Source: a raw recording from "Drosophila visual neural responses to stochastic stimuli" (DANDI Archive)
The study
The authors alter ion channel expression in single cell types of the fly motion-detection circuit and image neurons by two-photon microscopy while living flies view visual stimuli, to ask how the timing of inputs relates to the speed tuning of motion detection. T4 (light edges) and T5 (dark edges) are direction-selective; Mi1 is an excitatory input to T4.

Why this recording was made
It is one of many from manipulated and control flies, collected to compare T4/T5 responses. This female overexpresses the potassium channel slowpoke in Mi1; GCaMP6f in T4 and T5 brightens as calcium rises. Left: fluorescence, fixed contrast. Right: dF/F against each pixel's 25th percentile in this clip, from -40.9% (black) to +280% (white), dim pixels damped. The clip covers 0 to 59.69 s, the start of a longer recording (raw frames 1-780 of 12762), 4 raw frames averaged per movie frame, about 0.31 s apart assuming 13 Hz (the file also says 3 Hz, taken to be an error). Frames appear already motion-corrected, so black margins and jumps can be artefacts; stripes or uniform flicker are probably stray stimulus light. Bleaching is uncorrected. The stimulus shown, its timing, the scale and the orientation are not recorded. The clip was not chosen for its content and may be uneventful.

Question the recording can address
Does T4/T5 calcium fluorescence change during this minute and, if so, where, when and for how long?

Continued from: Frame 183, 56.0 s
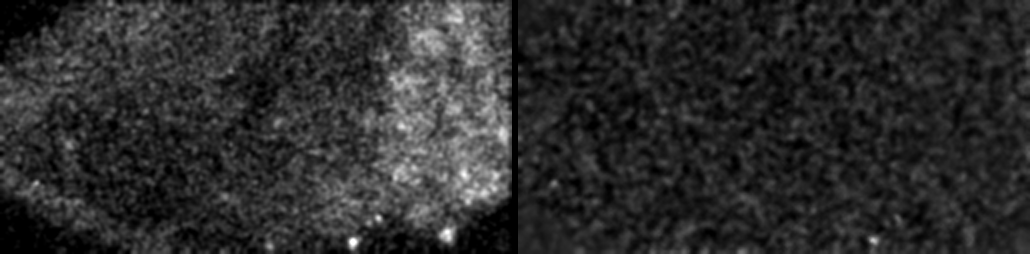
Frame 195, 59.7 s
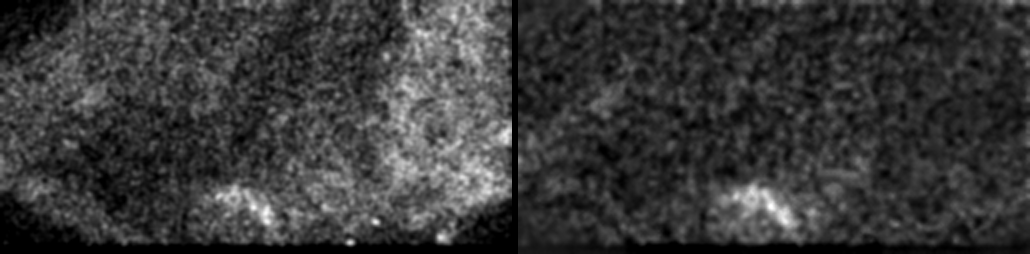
T4 and/or T5 arbors enter a fifth episode after about eleven quiet seconds, again starting at the tissue edge and moving inward. Background light begins to rise at about 57 s, also outside the tissue, and a weak patch on the far side of the neuropil and the lower converging band brighten faintly near 58 s. At 59.1 s a short, spotted strip lights up at the edge. At 59.4 s a branched group just inside it touches the dF/F display ceiling, and by 59.7 s a broader, curved group lies deeper and farther from the dense block. Raw fluorescence rises too, and the compact edge spots move too little to explain these steps.

The edge-to-deep order matches the first two episodes, and the 59.4 s group covers much of the site active at 11.4 s, so a light edge moving as in the first sweep is the likely cause. This onset is about 14 s after the last, but other flies respond at the same time, so the uneven interval belongs to the stimulus sequence rather than to irregular firing.

The clip ends mid-response. The dense block stays quiet, and slowpoke's effect cannot be judged without matched recordings and the stimulus record.

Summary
T4 and T5 neurons compute the direction of moving light and dark edges. From other work, their retinotopic arrays compare inputs from neighbouring points, and Mi1 excites T4 (PMC8891015). Here GCaMP6f reports calcium in both types together.

After a brief rise in the upper converging band in the first second, T4/T5 arbors fired in five episodes, each a sweep of local activity through the dimmer neuropil. The first (11.1 to about 14 s, weak tail to about 17 s) was the strongest, and the second (from about 23.4 to 26 s) the weakest; both ran from the tissue edge inward. The third (32.9 to about 35.7 s) and fourth (44.9 to about 47.7 s) ran the opposite way, and the fifth (59.1 s to the clip's end) ran inward again. Five other flies, including two genetic controls, show activity at closely matching times, and in the clear cases the same reversal of direction, although responses two and four are weak in some. The sweeps are therefore almost certainly driven by moving visual features. Weak activity at 39.7 to 43.4 s had no counterpart in those flies. The dense block showed no clear response.

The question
Answered for this clip, except for the cell type. T4 and/or T5 fluorescence clearly changes: raw signal and dF/F rise together in compact, branched arbors, mainly in the dimmer neuropil and sometimes in the converging bands. The frames at 7.7 and 56.0 s show baseline; 13.8, 33.8, 45.8 and 59.7 s show responses. Each complete sweep lasted about 3 s and single sites stayed above half their peak for about 0.3 to 1.2 s; onsets were about 10 to 14 s apart. True peaks are hidden by display saturation, and slow background changes are probably stray screen light. The movie cannot separate T4 from T5 directly or show what slowpoke in Mi1 does.

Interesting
1. Background light, also outside the tissue, rises around sweeps one, three and five and falls around two and four. The features were probably light edges alternating with dark edges, so T4 would dominate the odd sweeps and T5 the even ones. I am moderately sure of the polarity and less sure of the cells. One other fly answers the odd sweeps strongly and the even ones barely, which fits. The stimulus log and separate T4 and T5 labelling would test this.

2. The inward sweeps one and two follow one path, and the edgeward sweeps three and four follow another, nearer the dense block. Arbors tuned to opposite directions may lie side by side, as in the lobula plate layers (PMC6338461). I am moderately sure of the separate paths, unsure of the anatomy. Edges in four directions with a layer marker would decide.

3. A similarly branched group lights up at nearly the same place at 33.8 and 45.8 s. If these sweeps were a light and then a dark edge, this may be neighbouring T4 and T5 terminals of one column rather than one cell firing twice. I am unsure; single-cell labelling would tell.

